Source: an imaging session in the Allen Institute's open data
# Motor cortex when the water comes anyway: a barely needed conditioned neuron, and activity that fades as drinking begins

One neuron in this mouse's motor cortex was supposed to earn its water. Its fluorescence set the speed of a motorised drinking port, and the port reached the mouth on 134 of 136 trials. Yet for 36 rewarded trials in a row the neuron gave no clear burst of activity. Its glow between bursts was bright enough to drive the motor.

The session therefore shows the upper layers of motor cortex in an animal that needs only to wait for an approaching spout and lick it. The tissue changed little during the wait. It brightened as the tongue began reaching for the spout, stayed bright until the spout arrived and gave water, and returned to baseline about a second later, even when the tongue kept going at seven licks a second. In this patch of cortex, pooled activity went with getting the water much more than with drinking it.

## The circuit and the experiment

Layer 2/3 of motor cortex is a network of interconnected excitatory and inhibitory neurons that combines sensory and thalamic input and passes the result to the deeper layers that command movement. A brain-computer interface tests how this network learns by making reward depend on one chosen cell, the conditioned neuron. In the published version of the task, mice raise that cell's activity within tens of trials, and brief bursts deliver most of the port's travel in the last second before reward (Daie and colleagues, 2026, bioRxiv preprint).

The animal here was a water-restricted male, nine and a half months old, with its head fixed. It licked the port competently from the first trial, but its training history is not recorded. Its excitatory neurons carried the calcium indicator GCaMP8s, tethered to ribosomes. Such tethering confines the signal largely to cell bodies, at a cost in brightness (Grødem and colleagues, 2023, Nature Communications). A two-photon microscope imaged primary motor cortex 122 micrometres below the surface, near the top of layer 2/3, at 38 frames a second. A rest period of 2.6 minutes preceded 26 minutes of the task.

Each trial began with the port withdrawing by 7 mm, followed by a tone. The port then advanced at a speed set by how far the conditioned neuron's brightness exceeded a threshold, and it had ten seconds to arrive. The first lick after arrival released water. The next trial followed at least three seconds later, apparently waiting for the neuron's signal to dip. The tongue usually began touching the port while it was still moving, so most trials contain a stretch of dry licking followed by drinking. Only licks that touched the port were registered. The gain between neuron and motor was lowered in five steps, about thirteenfold in all.

Two kinds of signal are usable. One comes from 22 hand-picked cells monitored live by the interface, including the conditioned neuron. The other is the average brightness of the imaged tissue, here called the field, which pools many unresolved cells. Several thousand further outlines, drawn automatically afterwards, held almost no signal of their own, probably through a failure of image processing. The 22 cells fired sparsely: only six gave at least one clear calcium transient a minute, a transient being the brief brightening that follows a burst of spikes. Responses below are percentage changes in brightness, with standard errors.

## The conditioned neuron was hardly needed

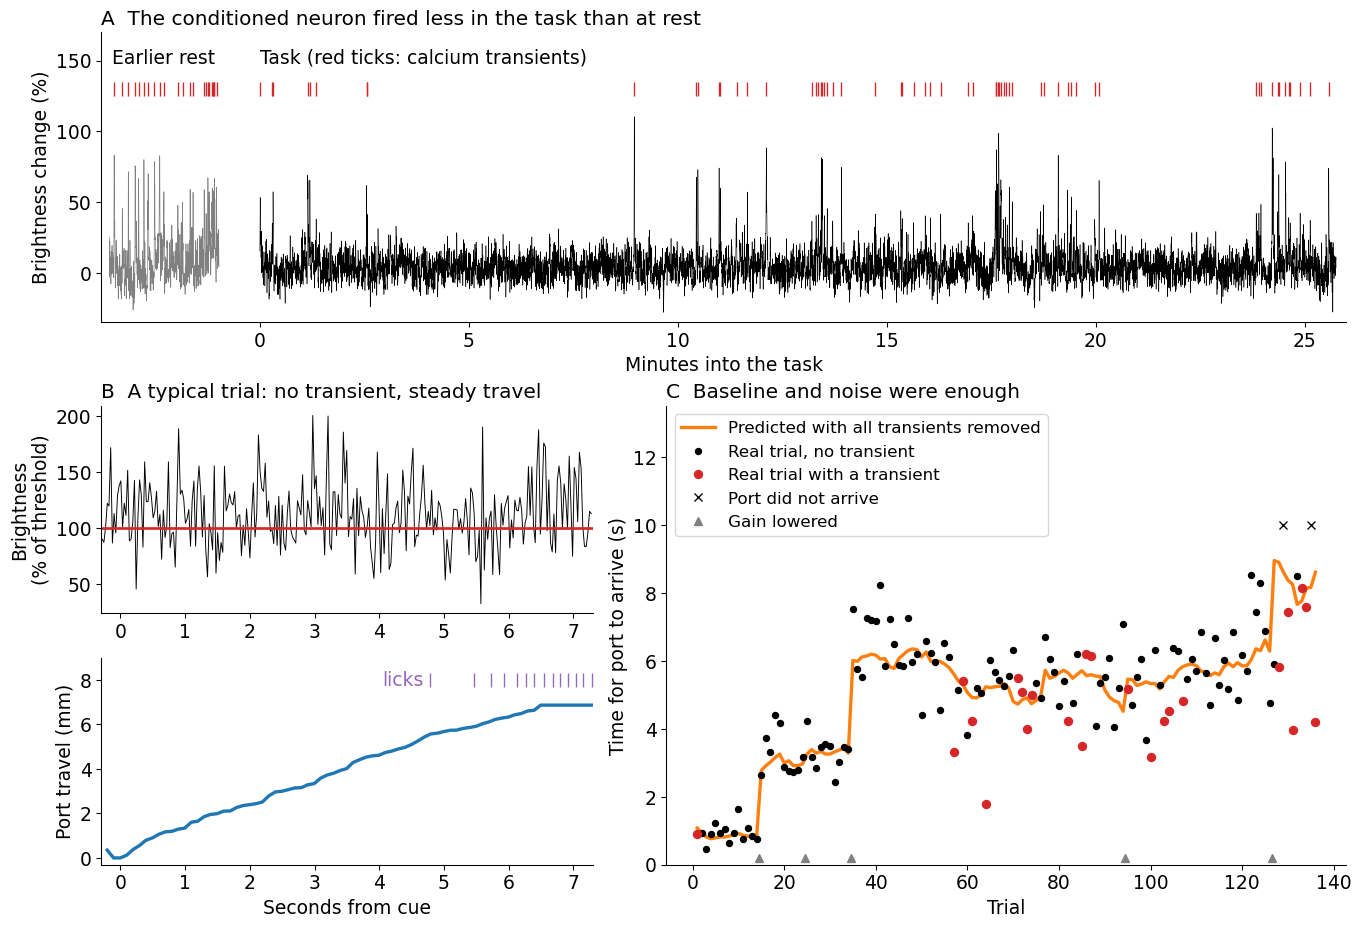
**1. The conditioned neuron fired less in the task than at rest, and no more often when firing could move the port.** At rest it was the busiest of the 22 cells, with 8.8 transients a minute. During the task it gave 63 in all, or 2.4 a minute. A typical transient raised its brightness by 44% and lasted about 0.8 s. They came in clusters separated by long silences, the longest lasting 6.4 minutes.

The cell did become more active as the session went on, with 8, 26 and 29 transients in successive thirds. That could be the beginning of learning, but the firing was not timed to the trials. Only 26 of the 63 transients fell while the port was free to move. Sliding the same transients to random times puts 27 there, with a chance range of 19 to 37. A weak preference could be missed, because bursts themselves cut approaches short. Even in the last third the rate was less than half the resting rate.

On average the cell also brightened by about 3% just before the first lick, which looks like motor preparation. A bump of about 2% appeared before the port passed arbitrary points along its track, however. Any upward flicker pushes the port forward, so the loop itself tends to produce such bumps.

One guess is that this neuron prefers quiet wakefulness and loses drive when the mouse is busy drinking. Twelve of its transients came in the last two minutes, when the mouse had mostly stopped collecting water. But cells are chosen for this task because they are active, so some fall is expected from selection alone, and a brief earlier look at rest gave only about three transients a minute.

**2. Baseline glow and noise moved the port.** The threshold matched the cell's typical brightness at rest, but the monitored cells as a group were about 11% brighter early in the task. Between transients the conditioned neuron sat about 15% above threshold, and it flickered by about 25% from frame to frame, as a dim signal made of few photons does. Seventy percent of these quiet frames exceeded threshold, and each one nudged the port forward. Only 24 of the 136 approaches contained a transient. On average, 8% of a trial's travel took place during one.

With every transient removed and the remaining frames shuffled, the control rule still brings the port in on virtually every trial. From trial 35 onward it predicts a median journey of 5.7 s, and the real median was also 5.7 s. The final surge described in trained control was absent. The port covered 1.2 mm in its last second, just what steady travel would give.

The link from cell to motor did work. Over the same trials, approaches with a transient took 4.8 s, against 5.9 s without, and one burst brought the port home in 1.8 s. A burst thus bought about a second on a reward that was coming anyway, which may be too weak a lesson to single out one neuron.

Performance even appeared to improve. At a fixed gain, between trials 35 and 94, journeys shortened from 6.5 to 5.3 s. About half of that is reproduced without transients, because the cell's baseline crept upward. Between about the fifth and thirteenth minutes it rose 7%, while the other cells rose by a median of 3%. Shared optical drift therefore covers less than half of the creep. The rest could be local drift, since a few other cells rose as much, or a real increase in firing too weak to resolve.

## What the circuit responded to

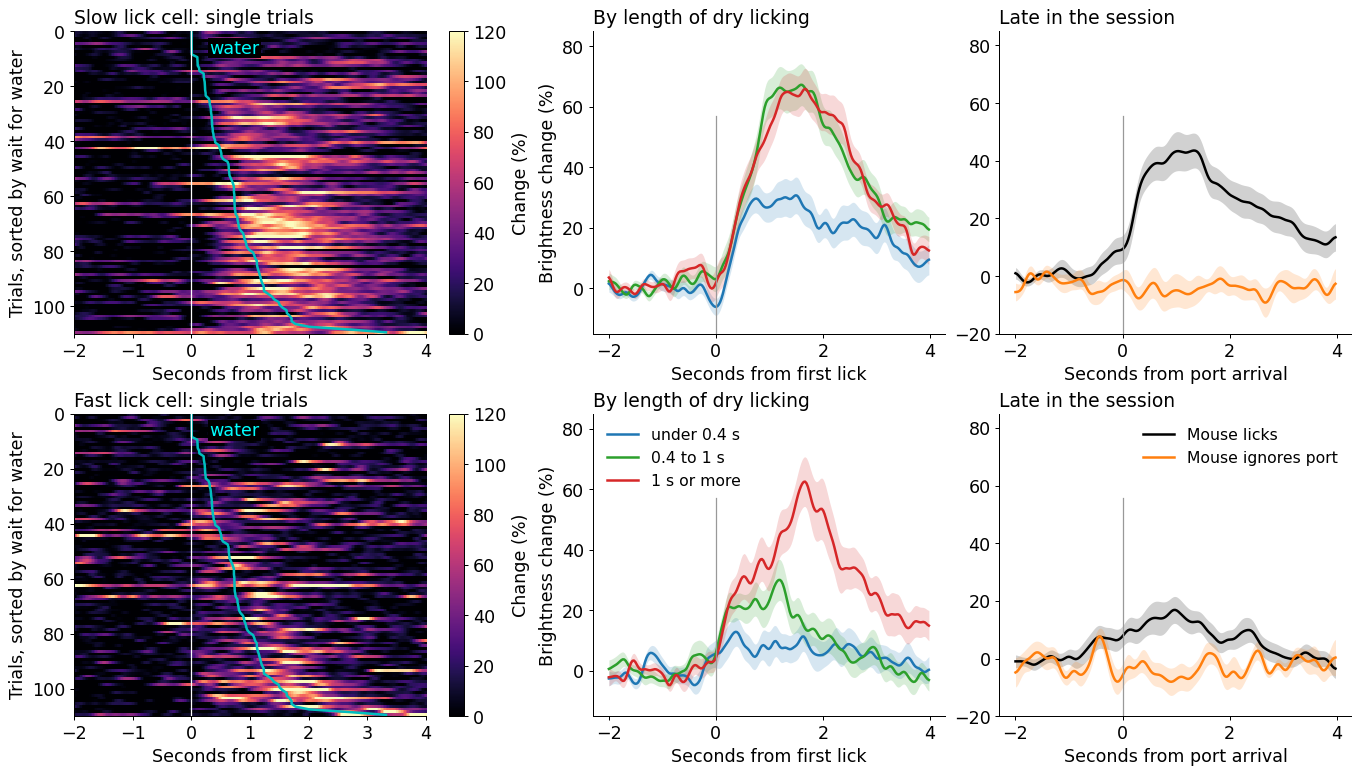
**3. Two cells responded strongly to licking at the approaching port.** These were the only cells of the 22 with large task responses, and they changed in the opposite direction to the conditioned neuron. From rest to task, one went from 1.5 to 4.4 transients a minute and the other from 0.8 to 6.5. Both responses far exceeded those found at randomly shifted times, and both repeated in odd and even trials.

The slow lick cell began to brighten about 0.25 s after the tongue first touched the port and peaked at 53% about 1.5 s after that touch. Its signal rose on 89% of the 110 rewarded trials that followed the first slowing of the port. It did not need water. When the port stayed dry for a second or more, the cell had already brightened by 42 ± 6% before any arrived.

The fast lick cell reached half its peak within 0.2 s of the first touch, and it kept building while licking went unrewarded. Just after water delivery it stood at 10% if dry licking had lasted under 0.4 s, at 26% after 0.4 to 1 s, and at 63% after a second or more. The relation held when time in the session was allowed for (rank correlation 0.55). The slow cell saturated instead, giving 25%, 62% and 62% in the same three groups.

The port alone was not enough, and licking alone may not be either. On ten late trials the port arrived and the mouse ignored it. Both cells stayed flat, whereas they rose by 36% and 13% on licked trials from the same period. Between trials the mouse sometimes licked the parked, empty port. In 21 such bouts the slow cell rose by only 8 ± 4% and the fast cell by 0 ± 8%, against 39% and 22% at the start of licking within a trial. Those bouts were short, came mostly in the first few minutes and began from a raised baseline, so this contrast is the less secure of the two.

Neither cell clearly led the first touch, so they are unlikely to launch the movement. They may receive feedback from the tongue and jaw, or take part in holding a long reach towards a moving target. A paw or posture movement that accompanies eager licking would fit equally well.

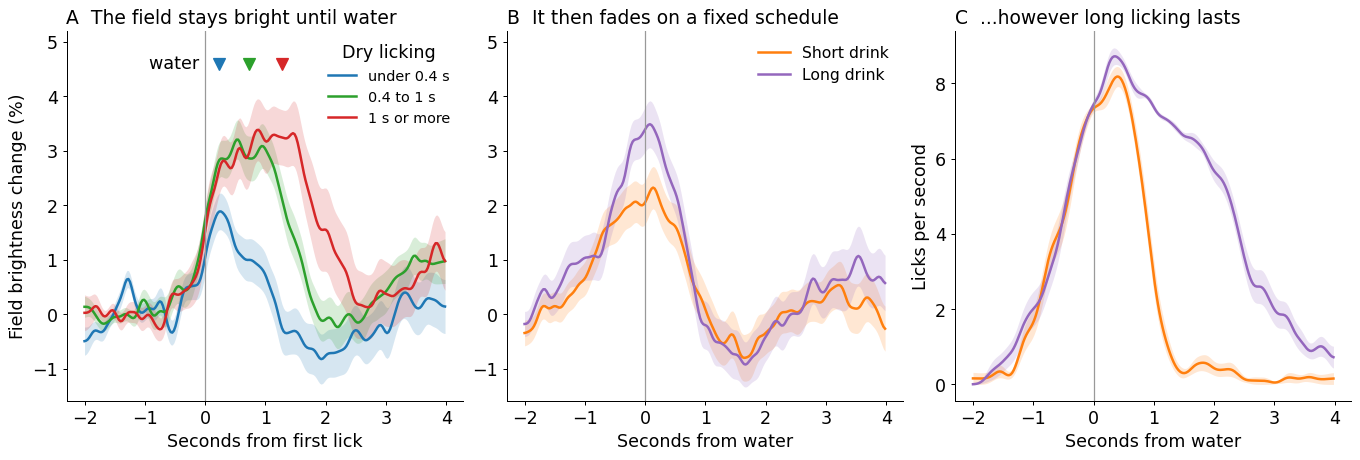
**4. Pooled activity rose with the first lick and faded after the water.** The field started to brighten about 0.4 s before the tongue made contact, which could reflect preparation or licks that fell short, and most of the rise came at contact. In the following half second it was up by 2.2 ± 0.2%, and 89% of the overlapping patches that make up the field brightened. Dry licking at the parked port raised it by only 0.9 ± 0.5%.

The duration of this activity depended on when water came. After short, medium and long stretches of dry licking, the field fell to half its peak 0.85, 1.4 and 1.9 s after the first lick. Measured from water delivery, those three times were nearly identical: 0.67, 0.72 and 0.59 s.

The length of the drink mattered little. The field fell to half its peak 0.67 s after water when the mouse drank for about 0.9 s, and 0.61 s after water when it drank for about 2.5 s. The 35 long drinks make the clearest comparison. In the half second before water, the tongue made 6.6 licks a second and the field was up by 2.9 ± 0.4%. Between 1 and 1.5 s after water, the tongue made 6.9 licks a second and the field was at −0.5 ± 0.4%. The same lick rate went with two quite different levels of activity. The slow lick cell was an exception, remaining 33% above baseline at that later time. So were the very fast trials that opened the session, when the field was still up by 1.8 ± 0.9%.

Licking also shakes the brain, and there was evidence of that here. Seven mostly quiet cells dimmed abruptly by 3 to 9% at the first lick, probably because the tissue shifted. Apart from the two lick cells, the conditioned neuron's monitored neighbours did not, on average, share the field's rise and fall. But the dimming ended about a second after the first lick regardless of when water came, and its size was unrelated to the field's response from trial to trial (rank correlation 0.10). Motion is therefore an unlikely source of the whole effect, though it and changes in blood volume may contribute.

Other work shows that the tongue and jaw region of motor cortex encodes the direction of licks and is needed for licking to the opposite side (Mayrhofer and colleagues, 2019, Neuron). This patch may lie outside that region, since the published task images the forepaw area. The licking rhythm itself is generally attributed to the brainstem. A plausible reading is that cortex is engaged while the tongue must find its target, and that brainstem circuits carry on with less cortical help once water is in the mouth. Inhibition recruited by reward could also end the activity. Because the port stopped moving at almost the moment water came, this session cannot tell which of those two events is the off switch.

## What changed over the session

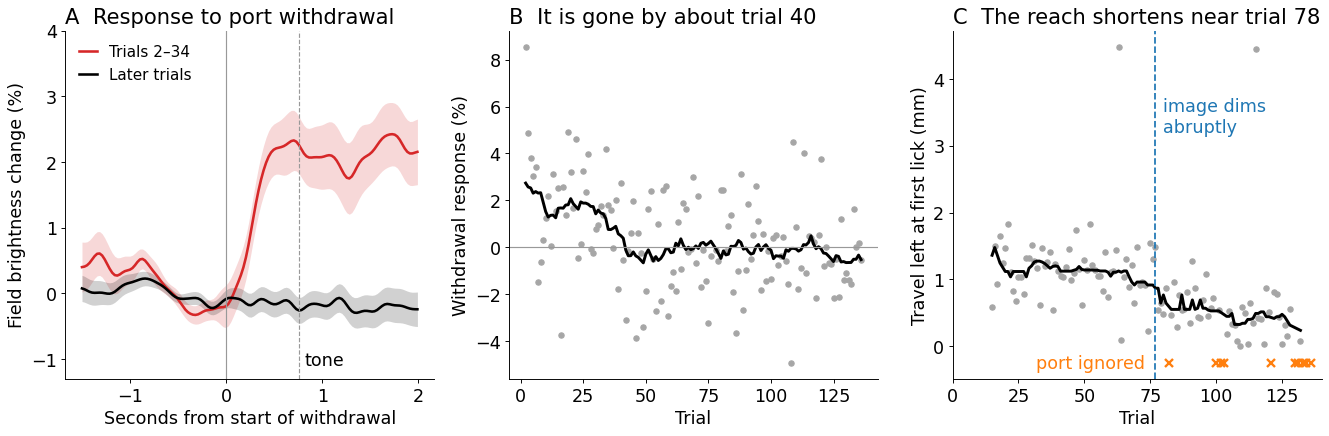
**5. The circuit responded to the port's withdrawal only early on.** Withdrawal ends one trial and announces the next. Over the first 33 withdrawals the field brightened by 1.9 ± 0.5%, nearly as much as it did for licking. The rise was under way by about 0.25 s, half a second before the tone. Over about 100 later withdrawals the response was −0.1 ± 0.2%. The tone added nothing detectable once trials had slowed.

The tongue touched the port during only one early withdrawal, but licks at a retreating port would go unregistered. The fast lick cell also responded early, by 12 ± 5%, and not later, so an unseen mouth movement may be involved.

The field's response vanished while its response to licking was at its strongest, so a general loss of signal does not explain it. Early trials had longer pauses before withdrawal, which could have made it more startling, but the decline persisted when pause length was allowed for. The field was also somewhat dimmer before early withdrawals, which could account for about two-fifths of the difference.

Two mechanisms fit. The circuit, or a movement that drives it, may simply habituate. Excitatory neurons in motor cortex are known to habituate to a repeated reward over days of conditioning (Lee and colleagues, 2022, eLife). Alternatively, withdrawal may have lost its value as a warning. It preceded water by 1.8 s in the first trials, by 4.1 s after the first slowing, and by 6.6 s after trial 34, which is about when the response faded. The delay grew along with the number of repeats, so the two cannot be separated.

**6. The lick cells weakened as the reach shortened.** The first touch followed the port's position and not the time since the tone. When the port was slowed at trial 35, the first touch moved from 2.7 to 5.1 s after the tone, yet it still came with about 1.2 mm of travel left. That distance may simply be the limit of the tongue's reach.

The distance later halved, from 1.1 mm in the ten trials up to trial 77 to 0.55 mm in the next ten, and it was 0.4 mm after trial 100. Dry licking shrank from 1.2 to 0.3 s. Growing satiety probably contributed, since drinks had already shortened from 2.4 to 1.2 s and all ten ignored ports came after trial 80. But at trial 77 the image also dimmed by about 10%, unevenly and within two frames, which points to an optical or mechanical jolt. A shift in the animal's position could have caused both the dimming and the shorter reach.

Between trials 35 to 55 and the trials after 100, the fast lick cell's response fell from 42% to 6% and the slow cell's from 58% to 31%. This could pass for plasticity. Once the length of dry licking is allowed for, however, little trend with time remains (rank correlations of −0.19 and −0.09). The cells may have kept much the same relation to behaviour while the behaviour that drove them became scarce, although the dimming makes early and late response sizes less comparable.

## What this session shows

In this one mouse, a high success rate and shortening trials arose without clear evidence that the conditioned neuron had come under control. This says nothing against the published learning effect, since the neuron was scarcely required to do anything. The clearest biological result lies in the surrounding tissue: its pooled signal near the top of layer 2/3 distinguished licking at an approaching port from drinking at a stationary one, and it switched between the two within about a second of water. The proposed handover from cortex to brainstem remains a guess. Pupil, whisker and limb movements were not available, so arousal and unseen movement could share in any of these responses. Delaying the water at a stationary port would show whether it is the water or the port's stopping that quiets the circuit.

